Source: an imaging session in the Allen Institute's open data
# A resting visual cortex that bursts, rebounds and only seems to anticipate

When a grating vanished from the screen, the visual cortex of this mouse went quiet for a moment. Then, with nothing to look at, most of its neurons became active again, just as the next grating was due. It looked like a prediction. But the same dip and recovery followed gratings shown at irregular times, and the recovery disappeared when the mouse ran.

The rebound belongs to a resting state that filled most of this session, in which neurons across two visual areas rose and fell together, irregularly, about once a second. Arousal ended that state, quieting the cells nearest the surface and driving the deepest ones in the primary area. Through all this the neurons kept an accurate record of what was on the screen, and showed little sign of caring whether it was expected.

## The circuit and the experiment

Primary visual cortex (V1) receives signals from the eye by way of the thalamus and passes them to the neighbouring lateromedial area (LM). In the textbook scheme, layer 4 takes the input, layers 2 and 3 relay it to other cortical areas, and layer 5 sends it out of the cortex. Predictive theories add that the circuit learns regularities and signals departures from them.

Two-photon imaging followed 2,112 cell bodies for 74 minutes in one 88-day-old male mouse, 1,306 in V1 and 806 in LM. Each area was sampled about 9.5 times a second at four depths, near 65, 190, 305 and 395 µm. These probably run from the top of layer 2 to upper layer 5. Excitatory and inhibitory neurons alike carried a fast calcium indicator, jGCaMP8s, concentrated in the cell body. Activity is given as the percentage change in fluorescence (ΔF/F). The two fields held mirror-reversed maps of visual space, as V1 and LM should.

The mouse had no task. In this session, labelled as the first of its protocol, it watched 1,248 cycles of four drifting gratings (90°, 45°, 0°, 45°) and a blank, each lasting 0.27 s. In about one cycle in nine the third item was replaced by a 90° grating, a 45° grating, a blank or a fourth stimulus not considered here, 35 times each. Other blocks showed 14 directions in random order, a 0° grating at irregular intervals, a grating with prerecorded motion, a patterned film and small patches for mapping.

The mouse ran for only 13% of the time, in 11 bouts. While it ran, its pupil was half as wide again, and it made about seven rapid eye movements a minute, against one every three minutes at rest.

## At rest, both areas burst together

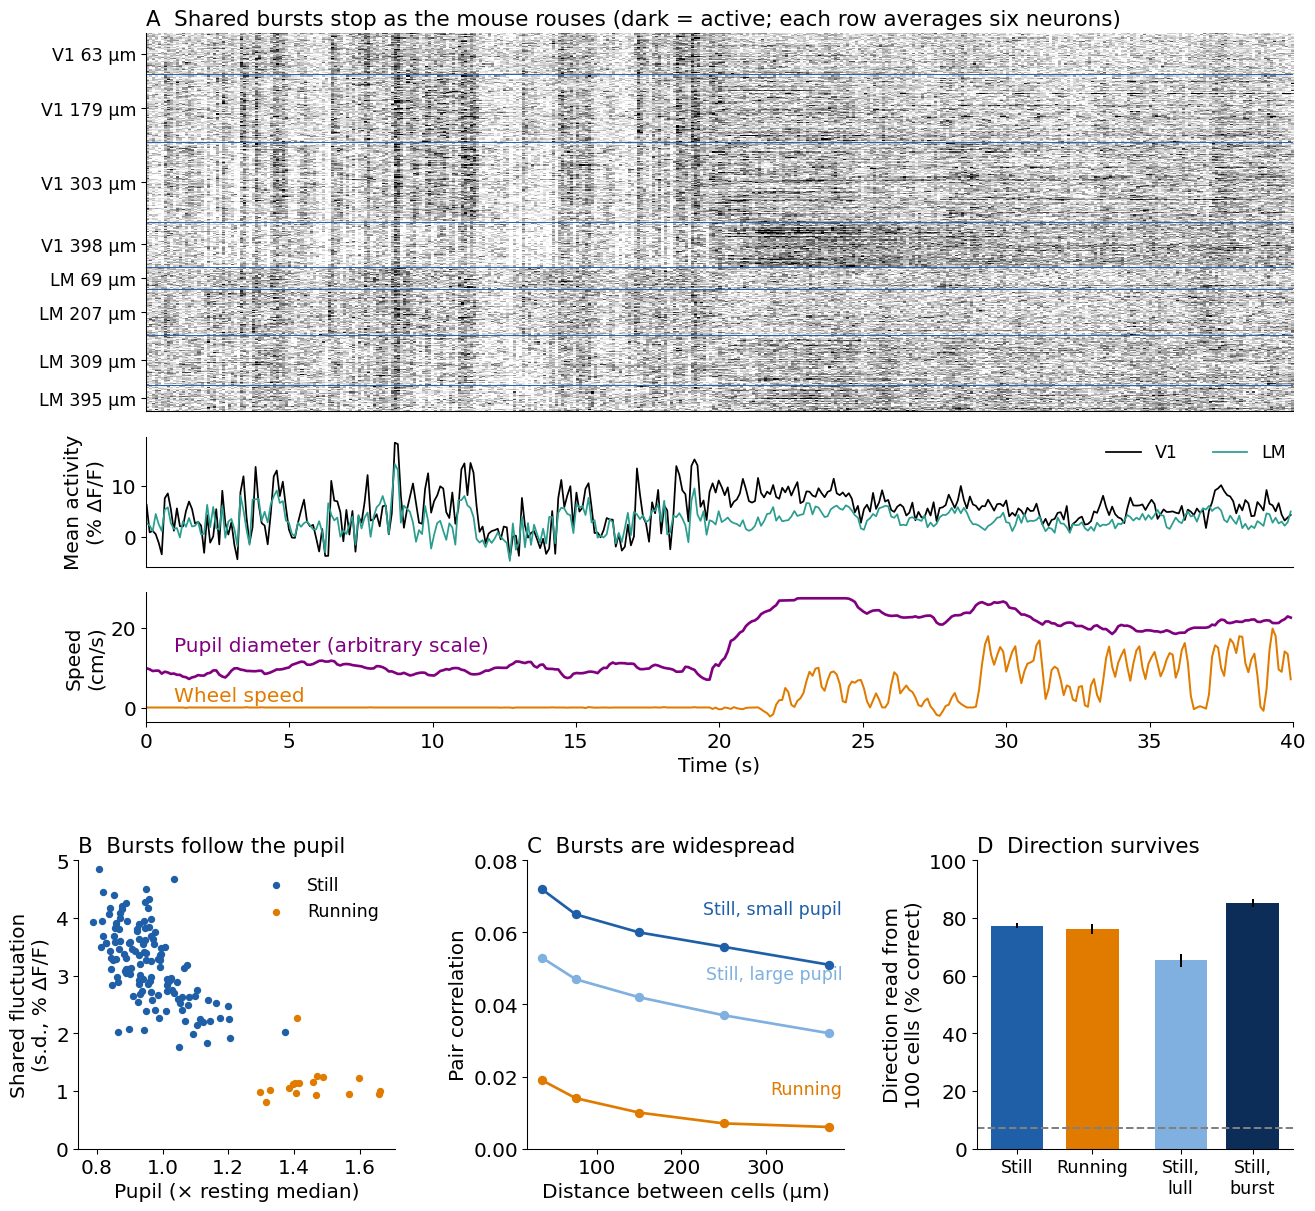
While the mouse sat still during the sequence, the population produced sharp peaks about 0.9 times a second, each roughly 0.3 s wide (panel A). They came just as often in the brief stretches of grey screen between irregular gratings. When the mouse ran during the sequence they fell to 0.06 a second. The contrast was weaker with other stimuli, which drive peaks of their own. During the film the rates were 0.5 and 0.3 a second, and the population fluctuated equally in both states.

The pupil tracked the strength of this shared activity (panel B). With the average response to the sequence set aside, the population mean fluctuated by 3.6% when the resting pupil was small, 2.6% when it was large, and 1.3% during running. Independent cells would have given 0.4%. Within rest alone, fluctuation and pupil size had a rank correlation of −0.59; shifting the two records against each other never gave anything beyond −0.25.

Nearly every neuron took part, but loosely. Two cells in the same area had a mean correlation of only 0.049 in the small-pupil state, and under 0.01 during running. Summed over hundreds of cells, those weak ties made the resting activity of V1 and LM correlate at 0.67.

Distance mattered little at rest (panel C). Cells at the same depth but more than 300 µm apart kept about 70% of the correlation of near neighbours. During running they kept about a third. Arousal thus removed a widespread signal and left a mostly local one.

Brain movement is a poor explanation, because the bursts were largest when the mouse was stillest and almost all cells brightened together. Stray light from surrounding tissue may inflate the correlations. Subtracting that light in full roughly halved them, but rest still exceeded running about fivefold.

Other work shows that pupil size follows the activity of noradrenaline and acetylcholine axons in cortex (Reimer and colleagues, 2016). The likely mechanism is that, when these inputs are weak, the cortex and thalamus alternate between active and silent phases. Neither transmitter was measured here.

## Bursts carry the stimulus with them

Such large fluctuations might be expected to bury the visual signal. They did not. The whole population identified which of 14 directions had been shown on 99.5% of held-out trials, where chance is 7%. Random sets of 100 neurons scored 77% at rest and 76% during running within the same block (panel D).

That equal average hid an uneven performance at rest. Gratings accompanied by a burst were identified 85% of the time, and those accompanied by a lull 65%. Here bursts and lulls are the top and bottom quarters of activity in a separate set of cells, during the response itself.

A burst did more than add a constant. From lull to burst, a neuron's activity during its preferred direction rose from 8.0% to 20.4%. During roughly perpendicular gratings it rose from 0.8% to 6.5%. The gap between the two, which carries the information, nearly doubled.

One possible reason is that shared excitation brings all cells closer to threshold, so those that also receive the right visual input gain the most spikes. But high or low activity just before a grating made little difference, 75% against 73%. These bursts may therefore be partly strong responses to the grating, rather than sensitive moments that preceded it. Whether the mouse's perception varies with them cannot be told without a task.

## A rebound that resembles anticipation

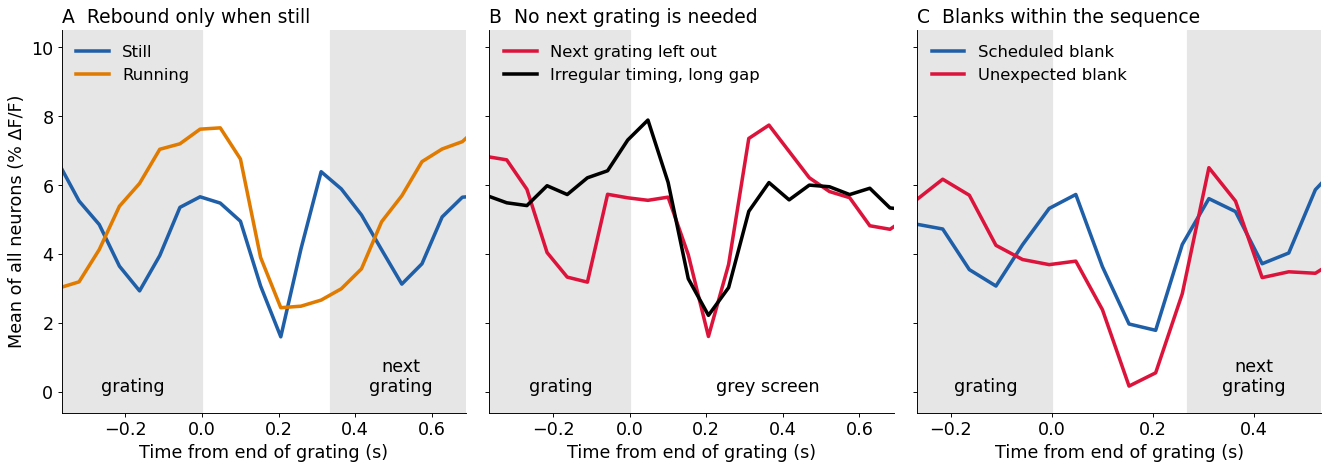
In two blocks, gratings lasting 0.37 s alternated with grey gaps of 0.33 s. In the running mouse, activity simply rose with each grating and fell after it. In the resting mouse, it dropped to a trough 0.2 s after the grating ended and climbed to a second peak at about 0.33 s (panel A). That peak was at least as high as the response to the grating itself, 5.8% against 5.1%.

Averaged over short windows around trough and peak, which blunt both, the rise was 2.9% at rest and −0.3% during running. It was significant in 70% of neurons, spread over all depths of both areas, and in 52% after the strictest removal of stray light. The next grating did not cause it: when that grating was left out, the rise was 3.9% (panel B).

Three observations argue against a timed prediction. First, the rise followed gratings shown at irregular intervals, with the same delay and a similar size, 2.4%. Second, after an omitted grating the next one was still due on schedule, yet activity did not dip and rose by less than 1% before it. Third, the rise also followed blanks inserted at random into a stream of gratings. What the circuit needed was an abrupt change on the screen. In the regular blocks, even the start of a grating caused a shallower dip with about the same delay.

Much of the rebound was simply a return to the resting cortex's high level of spontaneous activity. In the irregular block, a grey screen sustained 5.7% and a grating 6.2%. The trough is the real event, probably a brief shared silence after which the cells restart together.

Two details leave room for experience. Activity overshot its later level in the regular blocks but hardly at all in the irregular one, although that block used only 0°, a direction that gave weak rebounds in the regular blocks too. And the rebound was missing for the first 30 gratings of the session, appearing over the next minute, although later trials with a similar pupil size showed it fully. The circuit may have been picking up the rhythm, or settling in a way the pupil did not reveal.

Mouse V1 is known to produce visually evoked oscillations at 3–5 Hz (Einstein and colleagues, 2017), and such rhythms have been tied to its loop with the thalamus (Nestvogel and McCormick, 2022). Familiar stimuli promote similar oscillations (Gao, Lim and Chubykin, 2021). My guess is that the dip and rebound are one cycle of such a rhythm, set off by the sudden change of input. The imaging was too slow to confirm this, and unlike the rebound, those oscillations have also been reported in aroused mice.

## Running quiets the surface and drives the depths

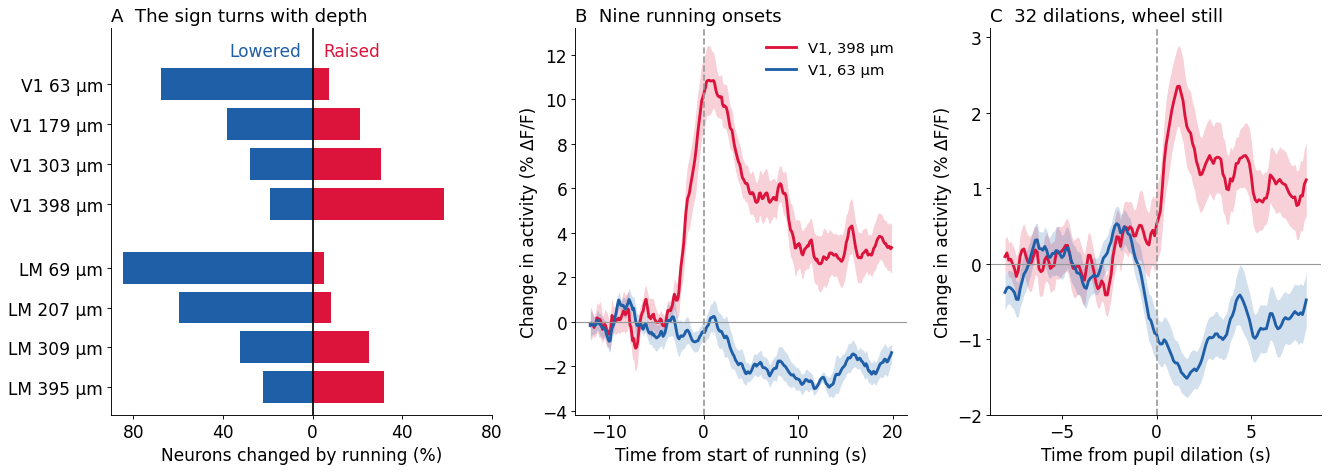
Running is usually said to excite mouse visual cortex. During the grating blocks here, it lowered the mean signal of 40% of neurons and raised that of 25%, where chance would give 2.5% each. Every depth held both kinds of cell, but the balance turned with depth (panel A).

At the top of V1, 68% of cells were lowered and 7% raised. At 398 µm the balance was reversed, with 19% lowered and 58% raised. LM had the same gradient, shifted towards suppression: 85% of its most superficial cells were lowered. Individual cells were consistent, their changes correlating at 0.62 between separate parts of the session.

These percentages probably overstate the suppression. The superficial tissue dimmed by 1–1.5% during running, perhaps through increased blood volume. With that background subtracted in full, 44% of cells at the top of V1 were lowered and 19% raised, while deep V1 barely changed. But slow dimming cannot remove sharp calcium transients, and those fell too. During the sequence, their rate dropped to 40% of the resting value at the top of V1 and 44% at the top of LM. Large transients became about 1.6 times as frequent in deep V1 and did not change in deep LM. The pattern held when horizontal eye position was roughly matched.

The superficial cells had not stopped seeing. Their selective response to a preferred grating was about 20% larger during running in V1, and about the same in LM. It shrank only in V1 at 303 µm, by about a fifth. What the superficial cells lost was probably the firing that resting bursts had given them.

The suppression also varied with the stimulus. It was much milder for regularly spaced gratings of 14 directions than for the sequence. During the film, superficial transient rates were about the same in running and rest, while deep V1 again rose 1.6-fold. That comparison is imperfect, since the mouse ran through much of the first showing and sat through most of the second.

In auditory cortex, activating layer 5 suppresses the upper layers (Onodera and Kato, 2022). The same circuit could produce this gradient. So could a neuromodulator that acts differently on each layer, and this session cannot separate the two.

## Deep V1 cells mark the moment of arousal

The deepest V1 neurons responded most to the change of state itself (panel B). Across nine running onsets, their mean activity rose by 10% ΔF/F in the first three seconds. Ten to twenty seconds later only a third of the rise remained. The corresponding surge in deep LM was 2.8%.

The surge reached half its height about 1.6 s before sustained running, and about half a second before the pupil was half dilated. It coincided roughly with the first twitches of the wheel, so it need not be a plan to move.

Locomotion was not required. On 32 occasions the pupil widened, by about a third, while the wheel stayed still (panel C). Deep V1 activity rose by 1.8% and superficial activity fell by 1.2%. Largely the same deep cells were involved as at running onset, with a correlation of 0.78 across cells. Deep LM showed no net rise.

These neurons probably receive a fast arousal signal, from neuromodulatory axons or the thalamus, of which the pupil is a slower readout. Whisking and shifts of posture were not measured and could contribute.

## Most neurons report the grating, expected or not

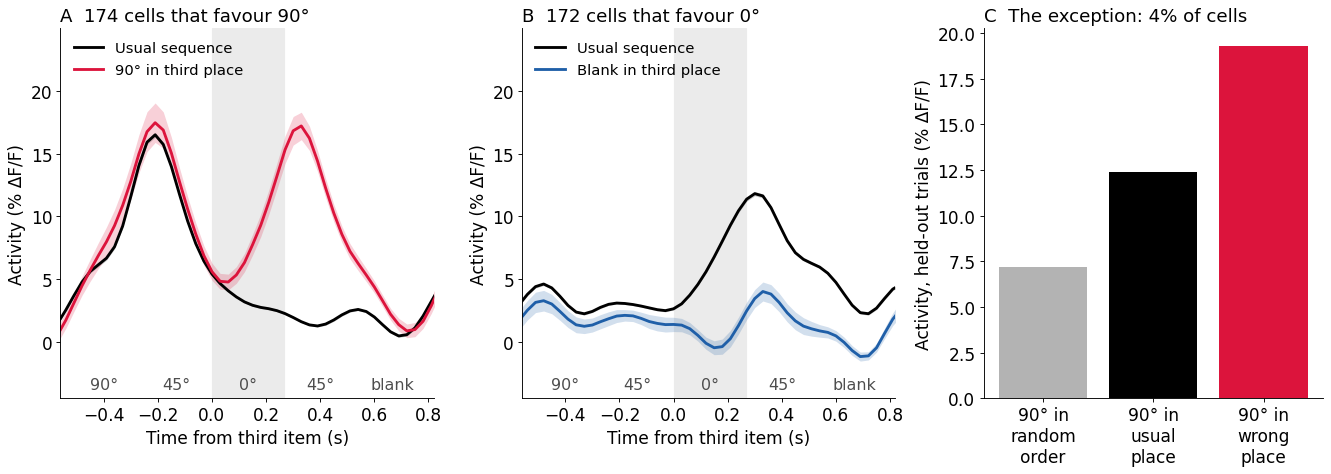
When a 90° grating replaced the usual 0° in third place, 24% of neurons became more active. That sounds like a large surprise signal, but a different grating should recruit different cells. The fair comparison is with the same 90° grating in its usual first place.

The 174 neurons that favoured 90° in separate blocks responded almost equally to both (panel A). The misplaced grating gave 1.08 times the expected response, with a 95% interval of 0.95 to 1.23. It gave only 0.80 times their response to 90° in a random stream, as mild adaptation would predict. Over all neurons, the misplaced and expected gratings in the same cycles gave 6.4% and 6.5%.

Nor did the circuit fill in a missing item. Cells that favoured 0° reached 9.7% when it appeared and 1.9% when a blank replaced it, with only a small bump at the time of the general rebound (panel B). The population's rebound after this unexpected blank started from a deeper trough than after the scheduled blank, but its peak was not reliably higher (panel C of the rebound figure). The pupil did not respond detectably to the violations.

There was one possible exception. Eighty-three neurons, 4% of the total, responded more to the misplaced 90° than to 90° in random order. The same test on the expected 90° typically found 15, though 38 in the very same cycles. Half of the 83 lay in V1 at 303 µm, and, oddly, over half normally preferred roughly the opposite direction. On held-out trials, cells chosen this way gave 19% for the misplaced grating, 12% for the expected one and 7% in random order (panel C).

They are the best candidates for error neurons here, but the case is weak. Just as many cells, 89, responded less to the misplaced grating than in random order, so responses shifted both ways between blocks. Most of the candidates also responded to the expected 90°. Their responses varied with gaze and pupil, which differed between blocks, though the excess survived rough matching for both. Across the population, about as many cells preferred the expected 90° (87) as the misplaced one (97), and ordinary effects of neighbouring gratings predicted part of that difference. No neuron exceeded its random-order response for all three violations examined: a misplaced 90°, a misplaced 45° and a blank.

Feature tuning and recent stimulus history probably explain most of these responses. After four days of training, another study found extra V1 activity when an expected transition was withheld, but no significant error response to substitutions (Knudstrup, Martinez and Gavornik, 2024, preprint). Twenty-eight minutes of exposure in a mostly resting mouse may be too little to build a strong expectation.

## Tuning is weak at the surface and mixed among neighbours

Overall, 86% of neurons distinguished between grating directions. At the most superficial depth only 69% did so in V1 and 49% in LM, against 84–95% further down. A hundred superficial cells identified direction about 40% of the time, and a hundred cells near 190 µm about 80%. An increase in responsiveness with depth has been reported before (O'Herron and colleagues, 2020). Full-screen gratings may suit the topmost cells poorly, perhaps because these cells are strongly inhibited by large stimuli.

Timing did not follow the textbook order. At rest, the tuned signal in LM reached half its height after about 0.14 s at both 207 and 395 µm, but only after 0.19 s at 309 µm, nearer the presumed input layer. V1 leaned the same way, with a smaller gap. The topmost cells were slowest in both areas, at about 0.22 s. Calcium reports the build-up of firing more than the first spike, so this need not mean that input arrives out of order.

Neighbours shared their state but hardly their preferences. A cell's tuning curve correlated with its own, measured in another block, at 0.66. For cells 20–50 µm apart the figure was about 0.02, and it was the same for cells stacked above one another. Only touching cells were clearly alike, at 0.16, and light leaking between them could explain that.

This arrangement may be why the resting cortex loses so little. A burst lifts a whole neighbourhood of differently tuned cells at once, and the stimulus is still written in which of them rise the most.

